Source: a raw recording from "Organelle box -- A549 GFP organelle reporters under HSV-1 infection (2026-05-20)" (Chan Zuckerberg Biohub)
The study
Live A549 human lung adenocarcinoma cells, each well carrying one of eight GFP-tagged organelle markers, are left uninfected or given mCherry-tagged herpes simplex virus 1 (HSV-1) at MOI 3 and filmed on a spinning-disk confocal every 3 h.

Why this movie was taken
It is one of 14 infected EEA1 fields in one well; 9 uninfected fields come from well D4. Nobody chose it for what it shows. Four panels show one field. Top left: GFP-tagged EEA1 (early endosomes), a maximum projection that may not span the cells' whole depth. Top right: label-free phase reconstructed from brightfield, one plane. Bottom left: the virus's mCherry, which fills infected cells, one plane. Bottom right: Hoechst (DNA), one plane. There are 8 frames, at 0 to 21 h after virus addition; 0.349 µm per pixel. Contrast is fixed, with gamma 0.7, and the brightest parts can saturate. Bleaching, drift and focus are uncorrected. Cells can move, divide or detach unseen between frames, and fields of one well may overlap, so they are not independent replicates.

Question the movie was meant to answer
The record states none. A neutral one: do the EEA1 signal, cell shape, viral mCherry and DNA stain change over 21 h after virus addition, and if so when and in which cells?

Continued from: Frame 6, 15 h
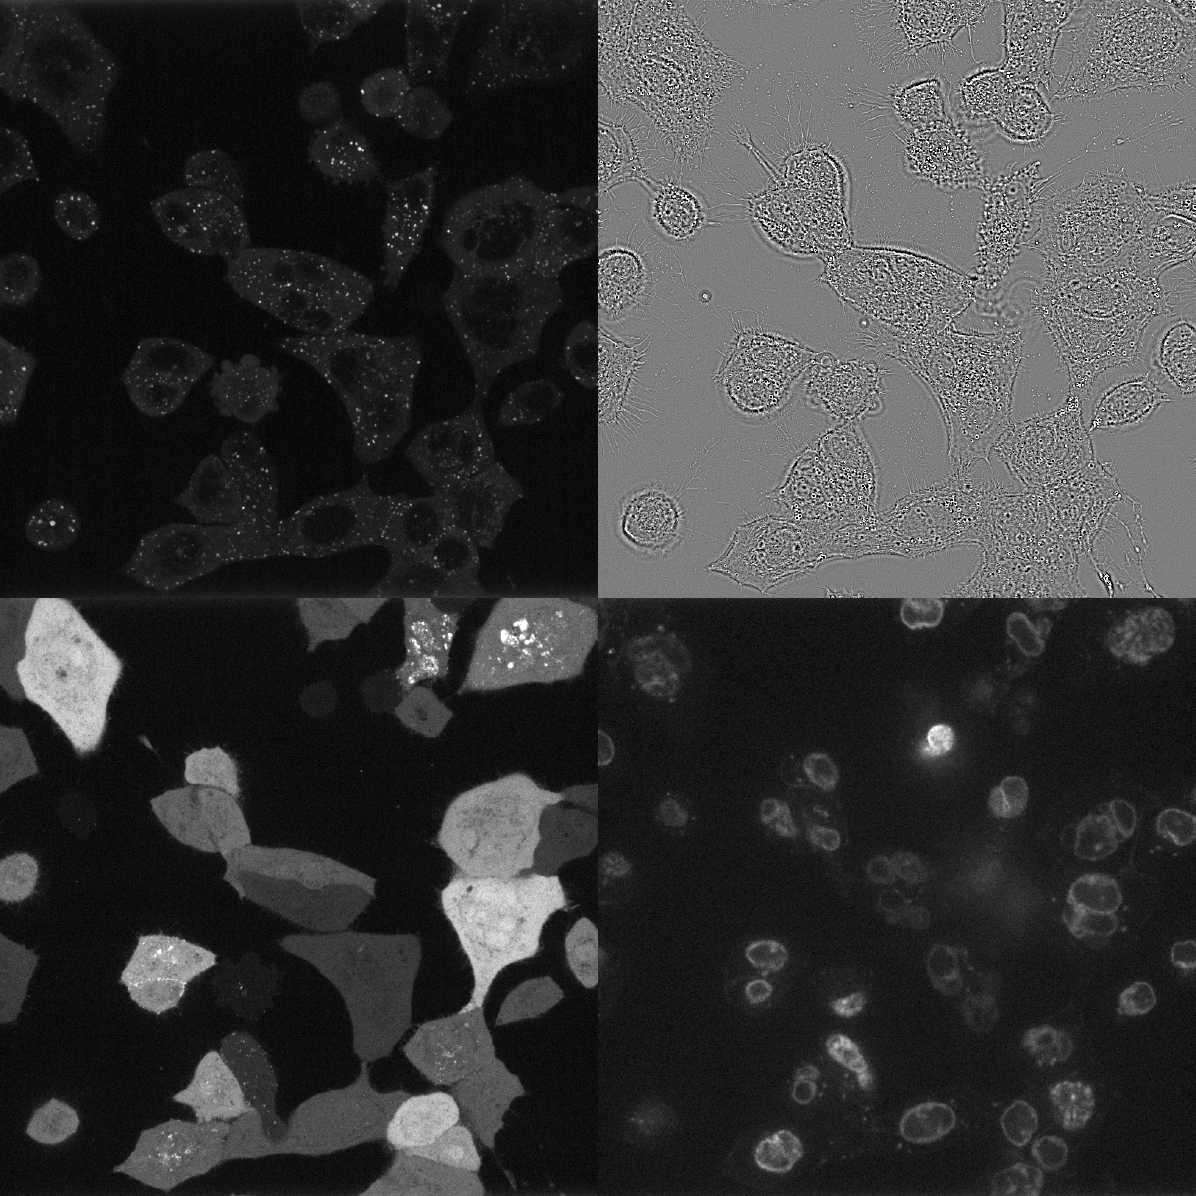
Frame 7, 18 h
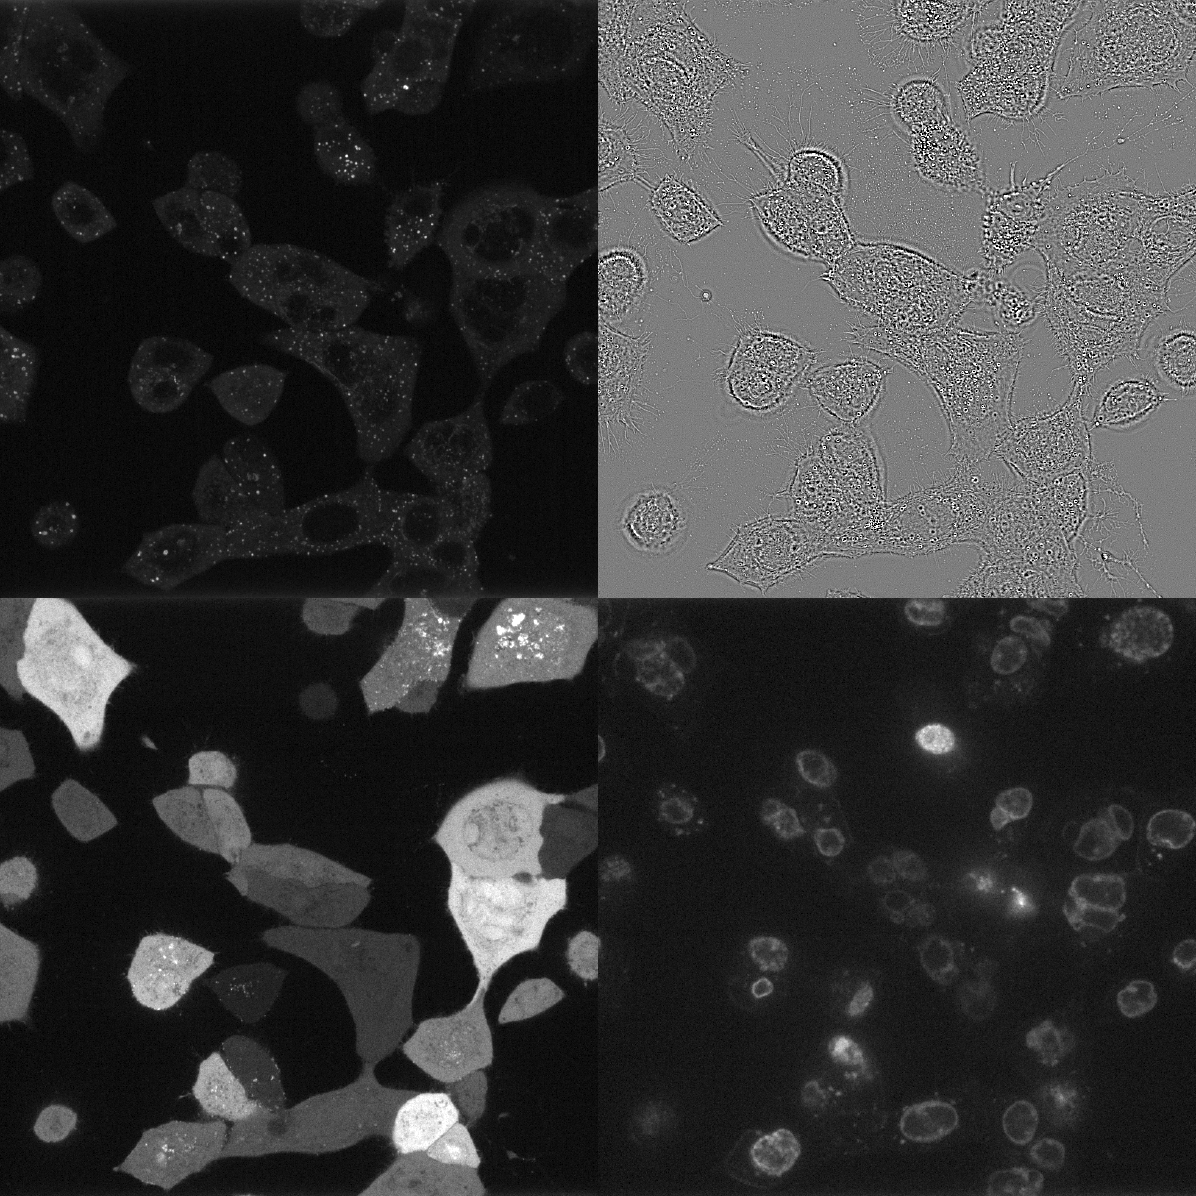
Late-starting cells are catching up with, and even overtaking, their neighbours. The small cell beside the spotted one has gone from about a third of its neighbour's mCherry at 12 h to slightly above it now, so the border between them is hard to see in mCherry although two separate nuclei remain. Matched levels alone could hide that boundary. HSV-1 glycoproteins can fuse cells, but fusion is rare in ordinary HSV-1 infection [PMC5962101], and nothing here requires it. In the upper right, the cell with coarse bodies has extended over the two small round cells' site, by spreading, overlap or possibly fusion, while a weaker patch stays distinct.

The formerly blebbing cell has re-spread with smooth margins, EEA1 puncta and faint mCherry, so its contraction was reversible. A rounded left-hand cell has also re-spread as its mCherry rose about sevenfold.

The lower-right cell has shrunk further and its DNA is blurred, probably dying. Beside the right-hand pair, an mCherry-dark ballooned body with bright DNA fragments is probably one of the floating dead cells, now in focus. The upper-central cells remain mCherry-dark with bright EEA1 puncta, though one has contracted.

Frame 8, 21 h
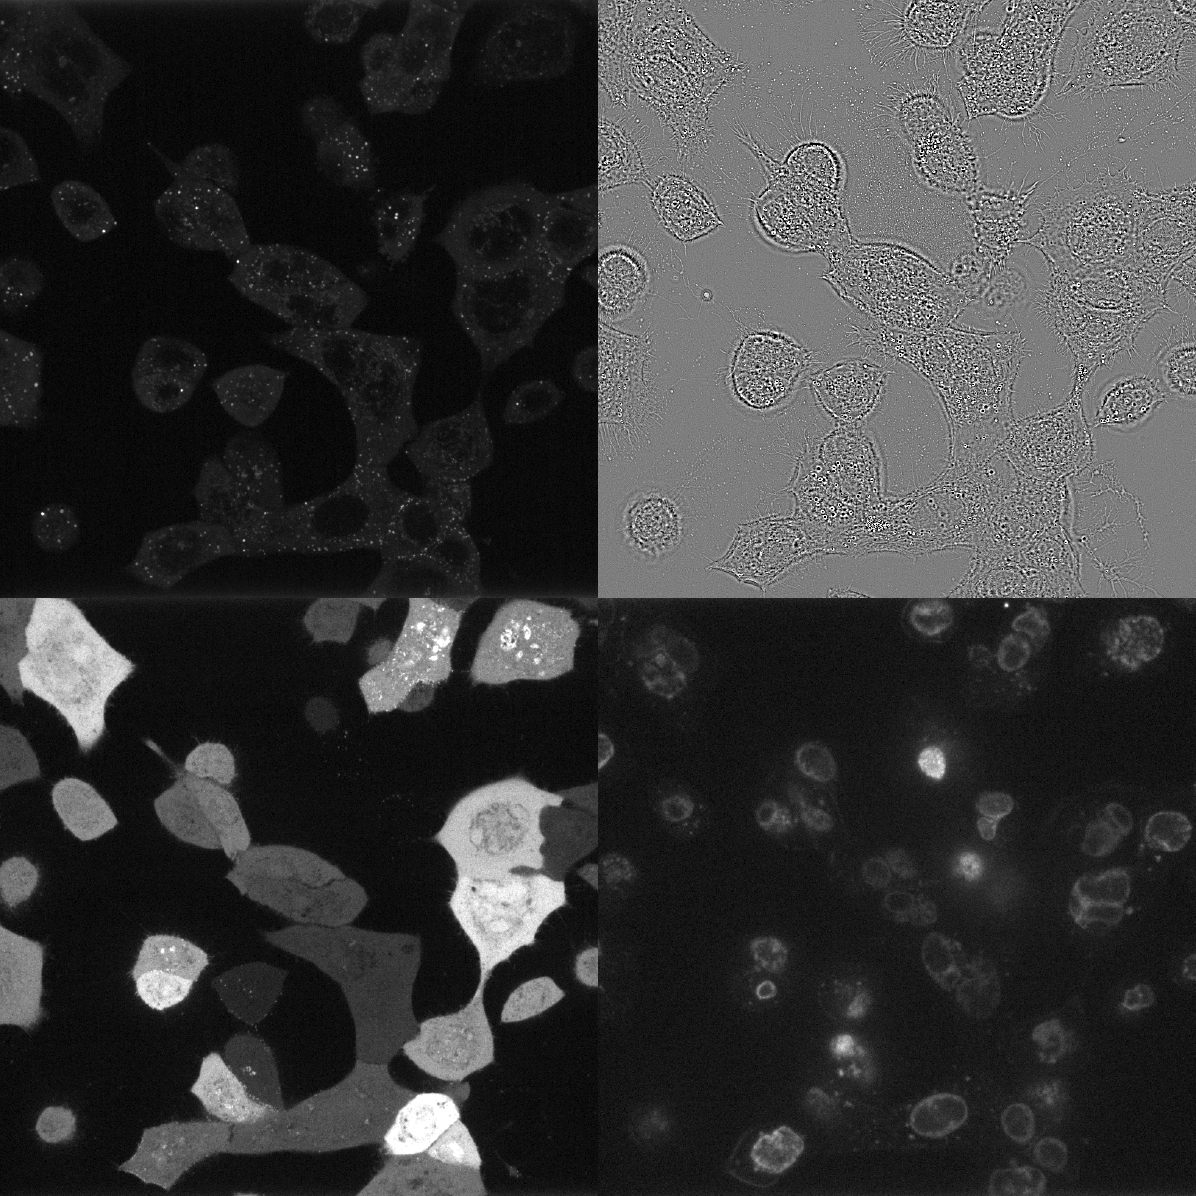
Viral expression has levelled off in the strongest cells while late expressers go on rising: mCherry is flat in the angular cell and the large upper-left cell, but has more than doubled in the small spindle at the left. The small cell beside the spotted one is now clearly the brighter of the two across a sharp border, so these two did not merge.

In the central pair the mCherry difference has shrunk from about twofold at 12–15 h to about 1.2-fold, and a cleft still runs between them. The fainter cell has kept gaining while the brighter one levelled off, which is enough to explain the convergence; cytoplasm mixing through fusion pores remains possible but unproven. The elongated lower pair has not converged: the spotted cell is still about one and a half times its neighbour and keeps its spots, though the brightest are weaker.

Strong expressers remain attached. EEA1 puncta have dimmed further in most cells, including one upper-central cell with no detectable mCherry, while fine puncta persist in positive cells, so EEA1 loss does not simply follow mCherry level. Beside the right-hand pair, the dead cell has become a pale ghost with one DNA clump in focus.

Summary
HSV-1 delivers its genome to the nucleus and redirects the host cell to viral production, while EEA1 reports early endosomes that tether and fuse incoming vesicles. At 0 h the A549 cells formed a nearly joined sheet with many EEA1 puncta and mostly smooth, filled nuclei. By 3 h many cells had begun to retract, although only two showed detectable mCherry. By 6 h the sheet had broken up, several cells had rounded, and DNA outlined the nuclear rim in some mCherry-positive cells, probably because viral replication compartments displaced chromatin, as known from other cells [PMC6832731]. Most cells were positive by 9 h; mCherry kept rising, then levelled off in the strongest cells by 18–21 h while late starters still climbed. Bright mCherry spots and coarse bodies developed in a subset. EEA1 puncta became steadily dimmer and fewer but persisted. A few cells died or probably died, some without detectable mCherry, yet many strong expressers stayed attached. Some rounded or blebbing cells re-spread. Cell fusion was not demonstrated.

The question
Largely answered. Viral mCherry clearly increases: two cells at 3 h, about two thirds of the cell area by 9 h, about nine tenths by 21 h, at different times in different cells; uninfected fields stay dark. Cell shape also clearly changes: the cells cover about 84% of the field at 0 h, 56% at 6 h and 45% at 21 h, but retraction and rounding do not track mCherry level. Three uninfected fields stay spread or fill in over the same time, as a second infected field retracts, so retraction goes with infection even where mCherry is undetectable. The DNA stain changes from filled nuclei to rims from 6 h, mostly in positive cells; later shrinkage or speckling affects a few, and uninfected nuclei stay mostly filled. Hoechst also dims in uninfected fields, so dimming alone is not viral. The brighter EEA1 puncta lose about 70% of their intensity from 3 to 21 h, in this and a second infected field, while uninfected fields hold nearly steady, so bleaching is not the main cause. The apparent EEA1 rise from 0 to 3 h coincides with sharper focus and is not reliable. Puncta dim most in expressing cells, but an mCherry-dark cell has dimmed too by 21 h. Focus and cell thickness may still contribute, and infected and uninfected cells are in different single wells.

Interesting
1. Contraction can reverse. The cell blebbing at 12–15 h had re-spread by 18–21 h with low mCherry, and other rounded cells also re-spread. Blebbing and rounding are known in HSV-1-infected cells [PMC7948757], so this could be transient actomyosin contraction rather than apoptosis. I am confident in the recovery, not the cause. Faster imaging with a caspase reporter and myosin inhibition, alongside uninfected cells, would test it.

2. Coarse mCherry bodies grow in two upper-right cells from 12 to 21 h without matching EEA1 puncta. They may be viral protein aggregates, late endosomes or lysosomes. I am moderately sure they are not mainly early endosomes, since projection and single plane differ. LAMP1 and viral-protein staining, then correlative electron microscopy, could identify them.

3. A few upper-central cells never show detectable mCherry for 21 h, yet they contract and their nuclei become lobed; they keep the brightest EEA1 puncta until late. They may be infected without expressing the reporter, or uninfected cells responding to neighbours or losing contacts. I am confident in the observation, not the explanation. Staining for immediate-early viral protein and viral genomes, and infection at lower dose, would separate these.

